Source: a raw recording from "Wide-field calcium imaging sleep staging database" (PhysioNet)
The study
A collection of GCaMP recordings from 12 mice, taken at 16.81 Hz and scored by the authors in 10 s epochs as wake, NREM, REM or artefact. This is one recording of many; nobody chose it for what it shows, and it may be uneventful.

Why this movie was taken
It is live widefield imaging of the whole dorsal cortex, as processed by the authors; single cells are not resolved. GCaMP reports calcium. The minute was picked to hold a change of state if there was one. Authors' scores: REM sleep for 0-30 s, awake for 30-60 s. Single panel; the front of the brain appears to be up. Mid-grey is baseline, white +2.4%, black -2.4%; outside the brain is black. One contrast is used for the whole movie, set separately for each movie. There are 504 frames over 0 to 60 s, each the mean of 2, enlarged 4-fold. Scale, GCaMP variant and genotype are not given. The whole-brain mean appears to have been removed, so shared slow waves are hidden and regions can look opposed. No stimulus is mentioned.

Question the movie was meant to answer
Does the spatial pattern or timing of the cortical signal differ between epochs scored as different states, and if so, where and when?

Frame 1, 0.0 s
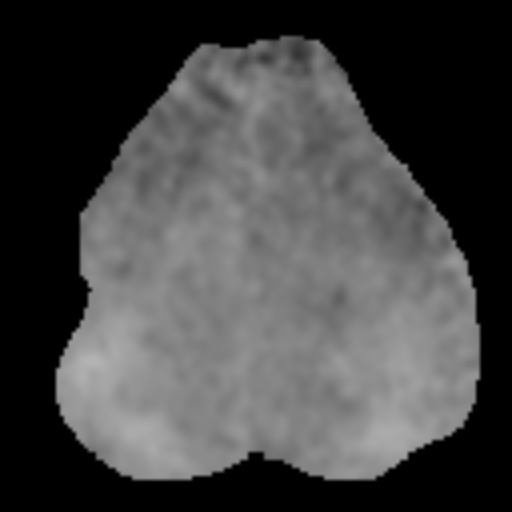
The system is the mouse dorsal cortex, with frontal and motor areas at the front, somatosensory areas lateral to and behind them, retrosplenial cortex along the posterior midline and visual cortex at the back. When neurons fire, calcium enters through voltage-gated channels and binds GCaMP, so each patch of cortex reports the pooled activity of many cell bodies and their processes, over tenths of a second. Callosal fibres and shared thalamic input normally make matching areas of the two hemispheres rise and fall together. In REM, known from other work, brainstem and basal forebrain cholinergic neurons keep the cortex activated while noradrenergic and serotonergic neurons fall nearly silent; waking restores that monoamine drive, along with movement and sensory input. The movie asks whether cortical patterns change across that switch.

At this moment, scored as REM, the cortex shows only a shallow gradient: posterior-lateral cortex, probably visual and neighbouring areas, sits slightly above baseline on both sides, while frontal and anterior-lateral sensorimotor cortex sits slightly below. The midline posterior cortex is near baseline, so no retrosplenial activation is evident here. Because the whole-brain mean appears to have been removed, the frontal dip may mean less activity than elsewhere rather than true suppression. One frame cannot identify REM.

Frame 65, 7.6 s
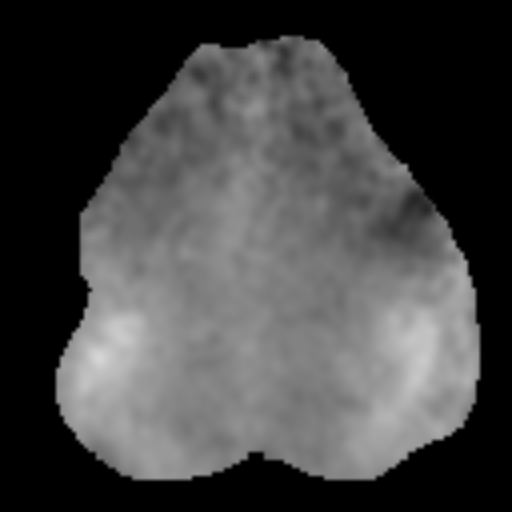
Within about 2 s, posterior-lateral cortex in both hemispheres becomes more active relative to the rest of the brain, doubling to about 1% above baseline and staying raised through 7.6 s. The paired patches brighten together and do not visibly travel, which fits matching areas coupled by callosal fibres or shared thalamic input. On one side the activity extends backward as a curved band, strongest around 5-6 s. The patches lie anterior and lateral to where primary visual cortex should be, so higher visual, auditory or posterior barrel cortex is a better guess than the visual core.

Anterior-lateral cortex on that same side, perhaps face or mouth sensorimotor cortex, falls further below baseline, reaching about -1%, with hardly any match opposite. From about 4.5 s the frontal pole also falls on both sides, by roughly 0.6%, together with the anterior sagittal sinus, which suggests a vascular or positional share in that dip as well as possible lower frontal activity. Removing the brain mean could exaggerate this opposition.

Sustained regional activity is compatible with internally generated REM drive, but does not identify it. In other mice, retrosplenial and visual cortex were most active in REM while motor cortex was suppressed (PMC9653484); here posterior midline cortex stays within about 0.1% of baseline.

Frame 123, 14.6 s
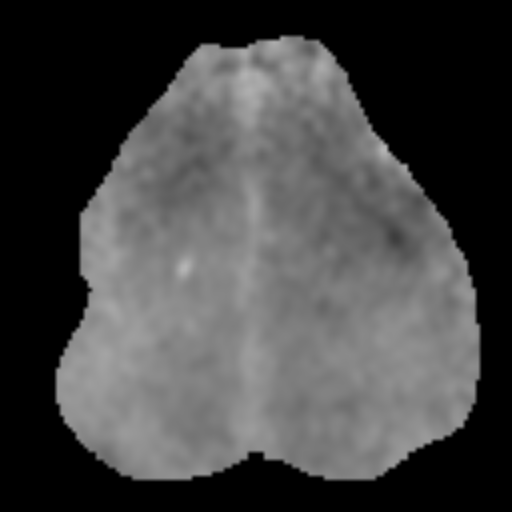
The paired posterior-lateral areas wind down together. Their activity holds until about 10 s, fades in both hemispheres over the next seconds, one side slightly ahead, and is below half its peak by 14.6 s, while the frontal dip becomes shallower. The episode rises and falls inside epochs scored as REM, so it is a fluctuation within the state, not a marker of it. The shared decay fits a common thalamic or neuromodulatory drive being withdrawn. The one-sided anterior-lateral dip outlasts it, shrinking to a small focus.

A pin-sized spot in parietal or limb cortex also brightens in one hemisphere from about 9 s, then another farther forward in the other from about 12 s. Each is only a few hundredths of the brain's width across, with sharp edges, and the first was darker than its surroundings during the opening seconds. A spot that small, reversing sign at one fixed place, is more likely a surface or penetrating vessel changing its shadow than a patch of firing cortex, which scattered light would blur; muscle-twitch feedback is possible but has no support here.

At 14.6 s a narrow midline strip brightens; it follows the sagittal sinus, so blood or movement is likelier than retrosplenial firing.

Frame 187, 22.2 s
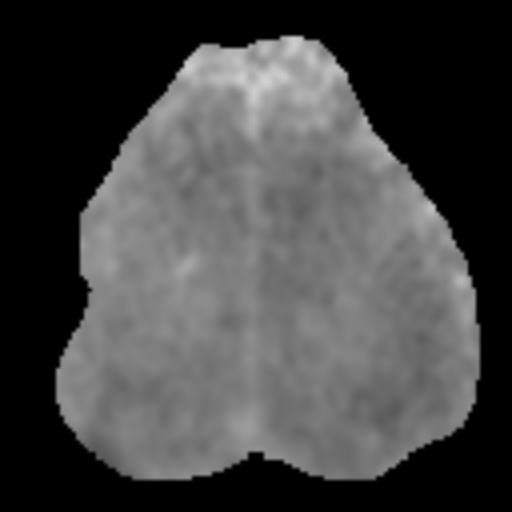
The cortex stays in weak, shifting activity with no new stable pattern, all within epochs scored as REM. Posterior and parietal areas of both hemispheres are modestly raised at 15.9-17.1 s, fade by 18.4 s, and rise again near 20.9 s, this time nearer the midline, probably in parietal or medial higher visual cortex. The paired timing would fit shared thalamic or callosal drive.

The frontal pole moves in mirror image, brightening near 18.4 s, dimming near 21 s and brightening again by 22.2 s, each rise together with the midline strip. That pairing follows the sagittal sinus and its frontal tributaries, so blood volume or slight brain movement remains likelier than a frontal burst. The pole covers too little of the brain for mean removal to create the whole opposite swing, so a shared vascular cause may contribute to the posterior changes too.

The one-sided anterior-lateral dip dissolves by about 21 s. Posterior-lateral cortex of both hemispheres continues its slow decline from the early episode, one side crossing below baseline near 18-20 s and the other lagging by a few seconds, so this is a shared drift with an offset rather than a one-sided event.

The small forward spot glows again at its old place from about 19 s, as a fixed vessel or surface feature would.

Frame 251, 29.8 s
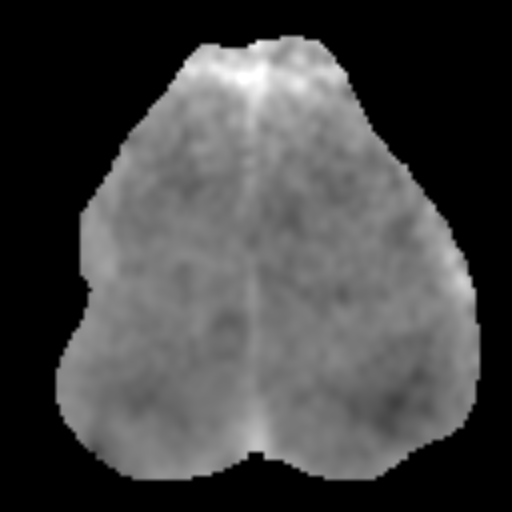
Near the end of the REM-scored period, posterior-lateral cortex, probably visual areas, becomes relatively less active in both hemispheres. The dip deepens by 24.7 s on the side that was already low, briefly as a curved band, and reaches about -0.7% by 29.8 s; a shallower counterpart opposite, lowest near 28 s, suggests shared thalamic or callosal drive.

The frontal pole has been brightening with the sagittal sinus since about 22 s and continues to climb, past +1% after 27 s, with the sinus's posterior end joining by 29 s. This vessel-shaped pattern favours changing blood volume or slight brain movement over frontal firing, and mean removal could deepen the posterior dip slightly. It might be an early sign of arousal, but similar brightening occurred earlier in REM, and 10 s scoring cannot time the awakening.

The two small parietal or limb-area spots overlap in time rather than alternating: one stays bright until about 27 s, while the other, faintly bright throughout, strengthens at 27-29 s and then flips to darker than its surroundings by 29.8 s. Its reversal within a second, at a fixed pin-sized site, points to a vessel or surface feature rather than a body-map patch answering twitches.

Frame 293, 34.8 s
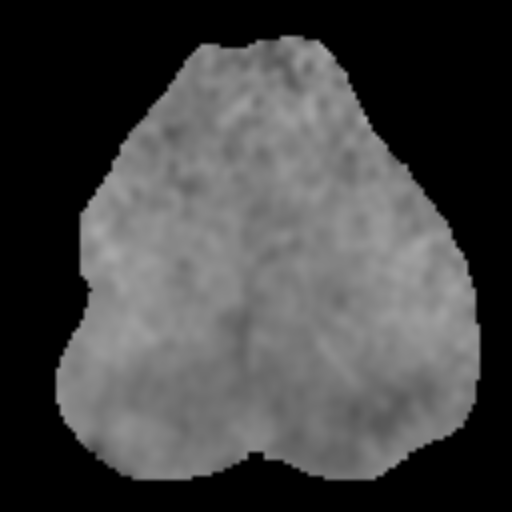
Across the scored switch to waking, the cortex shifts gradually rather than flipping into a new pattern. The frontal pole and sagittal sinus stay bright to about 31.5 s, then fade together and are near baseline by 34.0 s. Their shared fall again fits blood volume or brain position better than frontal firing, perhaps as vessel tone changes on arousal; in other mice, arterioles dilated in REM constrict within a few seconds of waking (PMC7758068).

Lateral cortex of both hemispheres, probably somatosensory including whisker areas, becomes modestly more active from about 32.3-33.2 s. One side gains about 0.5% and holds it, while the other gains about half as much and has slipped back by 34.8 s. Whisking, posture or touch after waking could drive this through the thalamus, but no behaviour is recorded here. Mean removal could lift these areas by about 0.1% as the front fades, too little to explain the gain.

The visual dip persists across the score boundary, so it does not separate REM from waking. By 34.8 s relative activity is also lower medially, toward retrosplenial cortex. Fine frontal texture and a thin, vessel-like parietal line suggest slight brain movement, compatible with waking.

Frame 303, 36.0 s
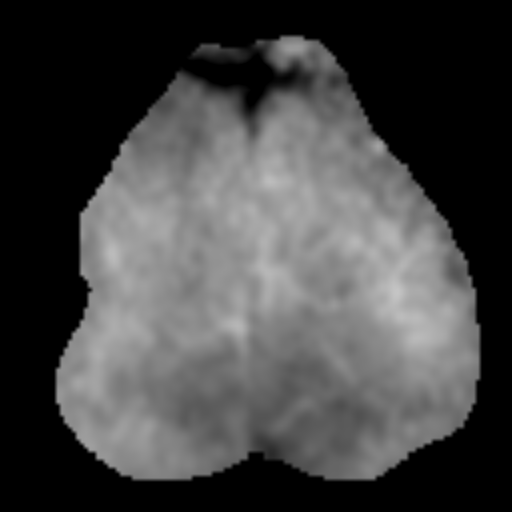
About 5 s into the wake-scored period, the mouse probably makes a sudden body movement that engages sensorimotor cortex and shifts the brain or its venous blood. Lateral somatosensory cortex, probably including whisker and limb areas, becomes more active from about 35.4 s in one hemisphere, gaining about 0.5% by 35.8 s; the opposite side has barely begun to rise by 36.0 s. Such a lag suggests input favouring one side of the body, or local drive, before callosal or bilateral recruitment. Touch, body-position feedback and motor signals could drive this, with noradrenergic and cholinergic input raising gain.

Almost simultaneously, the frontal pole darkens along its large veins and the anterior sagittal sinus, nearing the bottom of the scale within about 0.6 s. That shape and speed suggest vessel displacement or venous filling, not neuronal silencing. At 36.0 s the mid-posterior midline flips from dark to bright and medial sensorimotor cortex lightens with it; their joint onset within a single frame also favours movement over recruited cortex.

Medial visual and retrosplenial cortex stays relatively low. Mean removal would lift other areas as the front darkens, but only by about 0.1%, a small part of the lateral rise.

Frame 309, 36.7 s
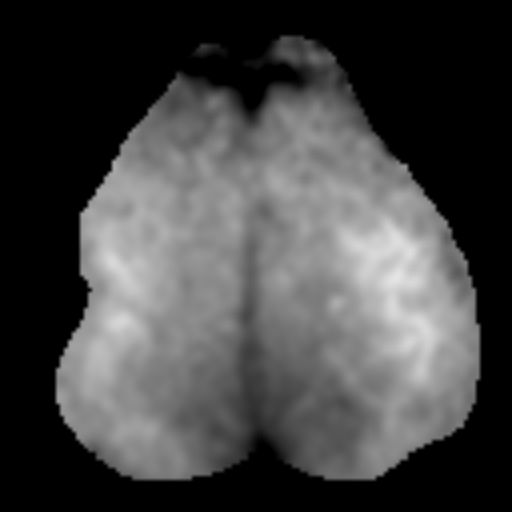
Lateral somatosensory cortex, probably including the whisker area, keeps gaining activity in both hemispheres, consistent with continuing sensory and motor engagement in the wake-scored period. The leading side is clearly raised by 36.1 s and close to 1% above its earlier level by 36.6-36.7 s; the opposite side starts in earnest only at about 36.2 s and follows with a weaker matching band. Whisking or touch relayed through the thalamus, with callosal coupling, is a reasonable guess. Its branched outline probably comes from surface vessels shading active cortex, not from separate cell groups.

The sagittal sinus goes dark along most of its length between 36.0 and 36.1 s and stays dark, while the frontal veins lighten partly for about 0.2 s, then darken again. Such quick, vessel-bound changes favour brain movement or venous filling. Medial visual and retrosplenial cortex remains relatively low, though the sinus now darkens its inner edge.

The medial brightening seen at 36.0 s vanishes within about 0.1 s, as a displacement would. The small parietal spot brightens again at or very near its old site while the veins swing, which favours a vessel feature over a twitch-driven patch.

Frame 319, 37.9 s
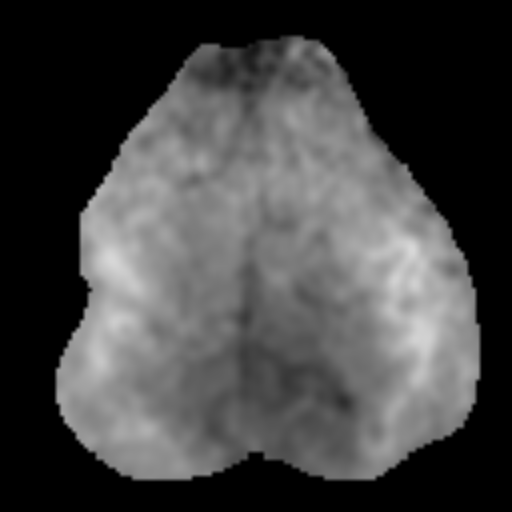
The mouse probably makes a second, briefer movement at the peak of the lateral somatosensory bout. Between 36.7 and 37.0 s the sagittal sinus flips from dark to bright, with intense wedges where side veins appear to join it; they peak at 37.0-37.2 s and are gone by about 37.5 s. This vessel-bound pattern and abrupt reversal suggest brain displacement or venous filling, not retrosplenial firing. The frontal pole recovers just afterwards, mainly between 37.6 and 37.9 s.

Lateral somatosensory cortex reaches its highest level on both sides during the venous flash, at about 37.3-37.4 s, then falls steeply as the frontal veins recover. The leading side loses about two fifths of its signal by 37.9 s and narrows; the other loses less. The recovering front can account for only about 0.1% of this through mean removal. The shared timing fits touch or whisker input ending with the movement, but it also means that the lateral signal is not independent of the movement, and a vascular or positional share remains possible.

Medial visual and retrosplenial cortex darkens with the venous flash and stays low. The small parietal spot lies at the end of a bright side vein and disappears by 37.9 s, further favouring a vessel.

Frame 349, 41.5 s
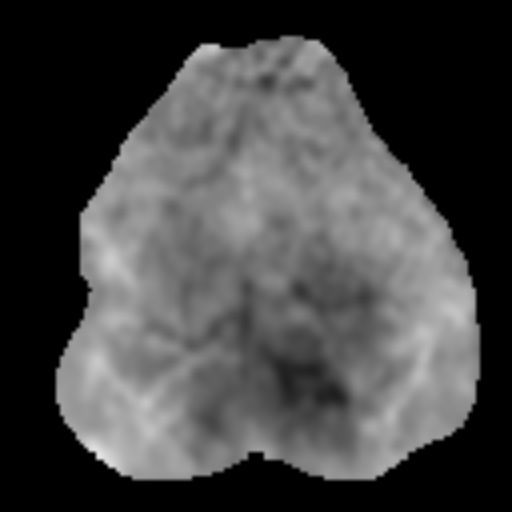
Lateral somatosensory cortex disengages in one hemisphere while waking is still scored, probably as movement-linked touch or whisker input subsides. The side that led the bout slides from about 0.8% above baseline at 38 s to about 0.25% by 41.5 s. The other side dips only slightly, recovers by 40-41 s and now carries the larger signal, so the two hemispheres have uncoupled. This decline shows that the lateral activation accompanied a bout within waking rather than marking the whole state.

Medial visual and retrosplenial cortex falls further only in the previously leading hemisphere, from about -1.0 to -1.5%, while its partner stays near -0.6%. Parietal cortex ahead of it has been falling since about 38 s. Because lateral activity is falling, mean removal against that region cannot explain the deepening, and a brain-wide term would not pick one side. Reduced local firing is possible, but so is a delayed blood-volume increase absorbing fluorescence; the sharp, branching dark cores favour some vascular contribution.

Opposite, adjacent dark and bright lines sharpen from 40.3 s, suggesting vessel calibre change or slight brain displacement. A thin bright line also outlasts the stronger lateral activation, so part of that earlier signal was probably vascular.

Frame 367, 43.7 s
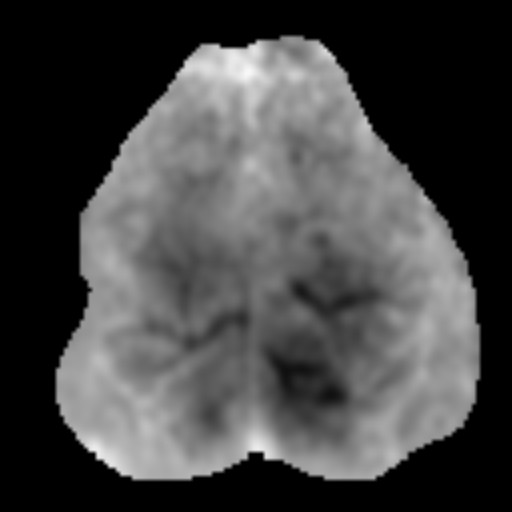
Blood vessels probably dominate the signal now, while the movement-linked activity of lateral somatosensory cortex finishes subsiding. The last active patch, in the hemisphere that had lagged, loses its outline by about 42.6 s and returns to roughly its level before the bout, within the wake-scored period.

Over parietal cortex, branching dark lines sharpen in both hemispheres, most clearly from 42.2 s in the previously leading one, and hold their position while deepening past -1.3%. Their fixed, vessel-like course fits haemoglobin better than falling neuronal activity. The cause is less clear: slow filling or dilation would absorb more light, but in other mice arterioles constrict after waking from REM (PMC7758068), in which case tissue brightening around large veins could leave the veins relatively dark once the mean is removed. A lasting small brain displacement, or imperfect haemoglobin correction if one was applied, could also do it. Medial visual cortex stays low, with equally sharp dark cores, so reduced firing there remains unproven.

The frontal pole brightens from 42.2 s and strongly by 42.9 s, followed by the posterior end of the sagittal sinus and a thin midline line by 43.7 s. Similar brightening occurred during REM, so it marks neither state; mean removal adds only slightly to the contrast.

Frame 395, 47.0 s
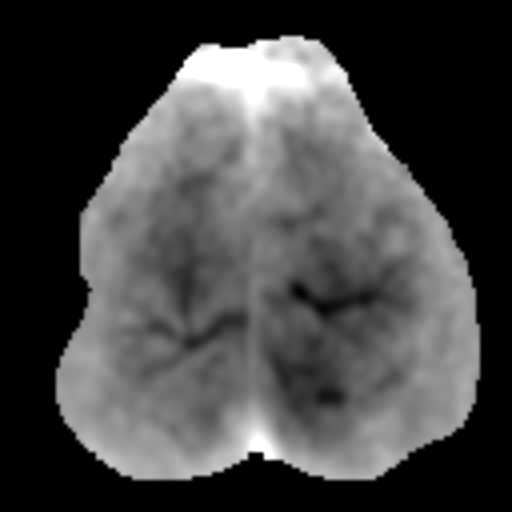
Blood redistribution or a small shift of the brain probably still dominates the cortical signal, in two pulses rather than one steady drift. The frontal pole and both ends of the sagittal sinus brighten at about 44.1-44.3 s, fall back by 45.1-45.3 s, the posterior end least, then brighten again until the pole reaches the top of the scale at 47.0 s. The parietal vessels follow the same course in reverse, paling by about 0.3% near 45.1 s and then darkening into finer lateral branches. The pole is too small a share of the brain for mean removal to cause a swing of that size, so a shared vascular or movement-related cause is likelier.

Lateral somatosensory cortex of the hemisphere that led the bout sinks with those branches, from baseline to about -0.5% between 46 and 47 s, with a weaker fall opposite. Blood in finer vessels or reduced firing could produce it; there is no new bout of activity.

Dark branching lines also emerge over frontal motor cortex, clearest in one hemisphere from 45.3 s, when the pole is dim. Mean removal alone would not draw such lines. Medial visual cortex eases, its broad dip shrinking by 47.0 s to a smaller core, so some neuronal recovery is possible.

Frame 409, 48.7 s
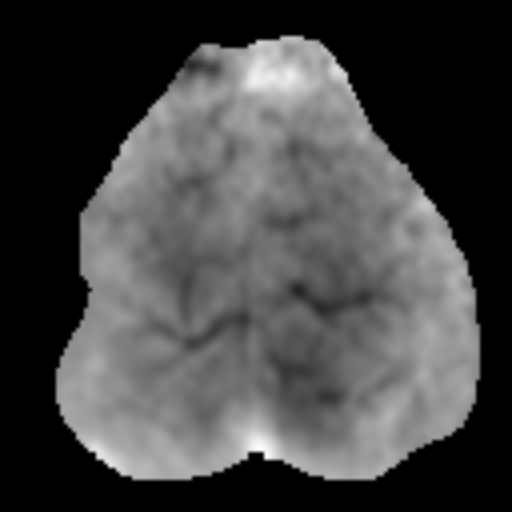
Blood-related signal in the cortex appears to relax gradually, then the mouse probably makes a small movement within the wake-scored period. The branching parietal vessels pale in both hemispheres from about 47.2 s, the more affected side easing from about -1.8 to -1.2% by 48.7 s, while brightness along the anterior sagittal sinus retreats. The one-sided dip in lateral somatosensory cortex recovers over the same period. This shared course fits vessels easing back toward their earlier state, with haemoglobin in large and finer branches changing together.

The frontal pole changes much faster: still near the top of the scale at 48.3 s, it drops on one side by 48.5-48.7 s, leaving a bright patch near the midline and a dark lateral focus. Its speed and asymmetry suggest brain displacement or venous filling rather than neuronal silencing. The posterior sinus stays bright, so the frontal drop is not a uniform venous change. Parietal paling began before that drop, although clipping could hide an earlier frontal decline.

The medial visual dip shallows along with the parietal vessels, which favours a shared vascular contribution. Lateral somatosensory cortex shows no clear paired bout, so this movement, if real, did not recruit it as the earlier one did.

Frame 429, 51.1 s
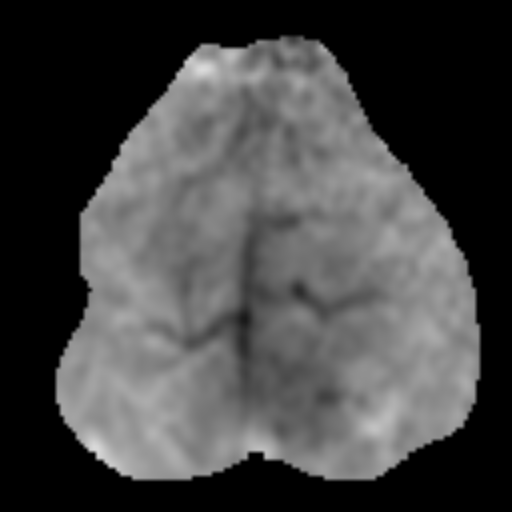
The large draining veins change unevenly while waking is still scored. The sagittal sinus darkens progressively, first from about 49.0 s near the point where a parietal side branch meets it, then as a longer line that reaches forward to a frontal branch by 51.1 s. Its posterior end loses most of its brightness. Over the same two seconds the parietal vessels pale in both hemispheres, most in the previously darker one. Slow filling of the downstream sinus as its tributaries empty would fit, as haemoglobin there absorbs more light, but a lasting small brain displacement could equally redraw these lines, so the direction of any blood shift is a guess.

The frontal pole behaves differently: its lateral focus flips from dark to bright at about 48.8 s, goes dark again near 50.0-50.2 s and is bright by 50.6 s. Such reversals support repeated small movements rather than alternating frontal firing.

The medial visual dip shallows but persists in one hemisphere, so some reduced activity there remains possible. Visual cortex farther back and to the side rises on both sides, to about half a percent above baseline by 51.1 s, as a compact patch in one hemisphere and more broadly in the other; shared visual drive is possible, as is receding blood. Lateral somatosensory cortex shows no paired bout.

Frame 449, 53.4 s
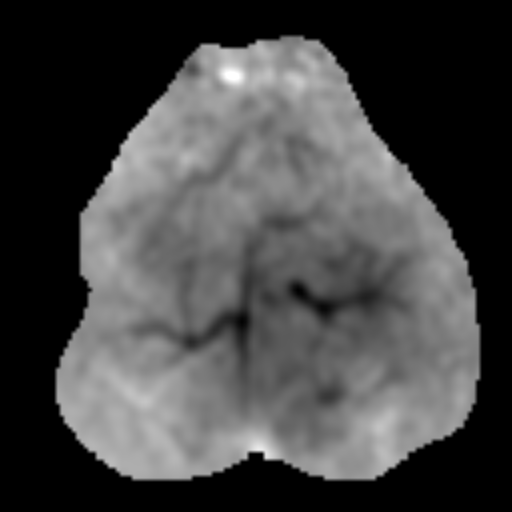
The mouse probably makes another movement within the wake-scored period, which shifts the brain or its veins. The anterior sagittal sinus darkens at about 51.2 s, then the frontal pole nears the bottom of the scale on one side by 51.6 s and is dark on both near 52.1 s, with a wedge running down the sinus. The first side reverses to bright by 52.8 s, the other by about 53.3 s. A vessel-bound change this fast and reversible suggests brain displacement or venous filling, not frontal silencing.

The parietal vessels of both hemispheres and the middle of the sinus stay relatively pale during the frontal dip, then darken together within about 0.1 s at 52.6 s, the moment the frontal veins start to reverse. That step is too abrupt for vessel dilation and has the same likely cause as the frontal reversal. In one hemisphere the vessels keep darkening until about 53.4 s, gaining lateral branches, and a diffuse dark surround spreads into lateral somatosensory cortex. This slower, one-sided part could be blood entering finer vessels, reduced firing or continued displacement. Mean removal can supply only about 0.1% of it.

Lateral somatosensory cortex shows no clear paired bout that would have called for a local blood response.

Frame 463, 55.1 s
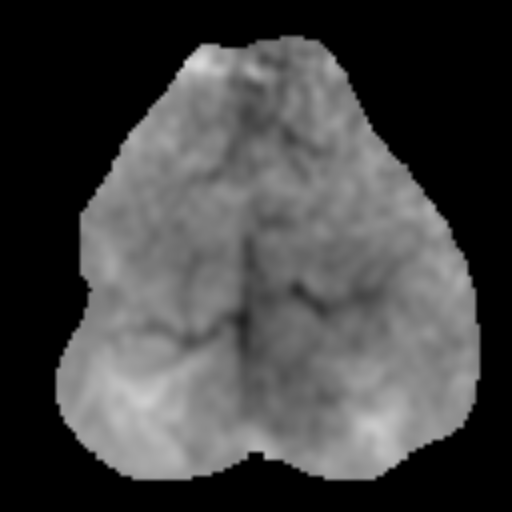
The parietal response to the last movement spreads into finer vessels and then subsides. The main vessel in the more affected hemisphere is darkest near 53.3-53.4 s and pales slowly until 55.1 s, while the diffuse dip around it, probably in somatosensory cortex, is deepest at about 53.7-53.9 s. A fainter dip appears opposite, and both mostly fade by 54.9-55.1 s. The dip peaks a little over a second after the abrupt frontal reversal, a plausible delay for blood, but it began with that reversal, so displacement or reduced firing could also contribute. It resembles the one-sided dip at about 47 s, which likewise peaked while the frontal pole was bright.

The frontal pole goes black on one side from about 53.5 to 54.1 s while the other is bright, then the dark side turns bright by 54.5 s. Such opposed, reversing flips suggest further brain displacement, and dark lines then converge on the frontal midline.

Posterior cortex, probably visual areas, is raised in both hemispheres: one side peaks near 54.1 s at just over 1% and stays high, while the other dips with the vessels and regains its earlier level by 55 s. These patches lie farther back than the paired REM patches, so they do not repeat that episode; visual activation or receding blood could produce them.

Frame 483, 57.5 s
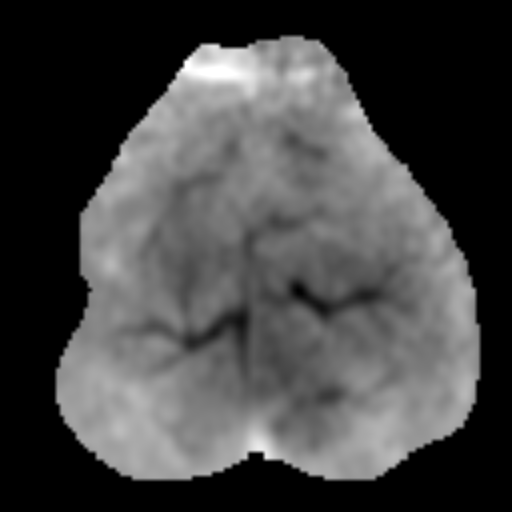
The parietal surface vessels darken again, while the paired activity of posterior cortex, probably visual, subsides within the wake-scored period. The vessels hold nearly steady from 55.5 s, then deepen in both hemispheres from about 56.5-57 s, gaining side branches by 57.5 s. A diffuse dip ahead of them, probably in medial somatosensory and motor cortex, grows with them; added blood in finer vessels fits, though reduced firing could contribute. The middle of the sinus pales slightly at the same time, so sinus and parietal vessels do not simply rise and fall together.

The frontal pole flares on one side at 55.9 s, dims, then brightens as a broader band along with the posterior sinus end as the parietal vessels deepen. The same mirror-image coupling occurred near 47 s and 53-54 s, so the parietal darkening is better seen as another cycle of a shared vascular or positional change than as a delayed response to the movements around 54 s. A spontaneous oscillation of vessel tone is one guess.

Mean removal could exaggerate this opposition by about 0.1-0.2% and could also lower posterior cortex, so that fading need not mean neurons fell silent.

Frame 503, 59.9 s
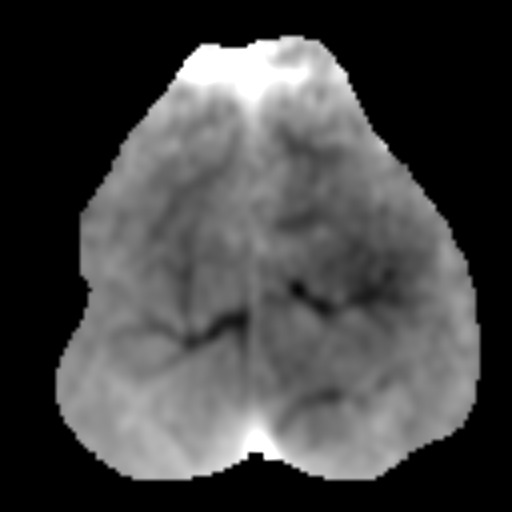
Somatosensory cortex of one hemisphere, probably limb and whisker areas, sinks into a diffuse dip as the wake-scored minute ends. The fall starts with the vessel darkening near 57 s, sharpens ahead of and lateral to the main parietal vessel from about 58.7 s and reaches about -1% at 59.5-59.9 s; the opposite side falls less than half as far. It is the third such dip in this area, after those at about 47 and 54 s, each coinciding with a bright frontal pole and dark parietal vessels. Recurrence every six to seven seconds fits an oscillation of vessel tone or repeated shifts of the brain better than separate neuronal events, although reduced local firing remains possible. No calcium bout here clearly preceded it.

Meanwhile the medial visual and retrosplenial dip in that hemisphere, deepest near 58.3 s, shallows, and the main vessel thins medially. The frontal pole saturates by 57.9 s and stays there without flipping, while the anterior sinus loses its dark line, suggesting a sustained vascular change or displacement.

Across the minute, waking differs mainly in the paired somatosensory bout near 35-38 s and in stronger vessel-bound signals. Neither begins clearly at the 30 s boundary, and one transition cannot establish a state signature.

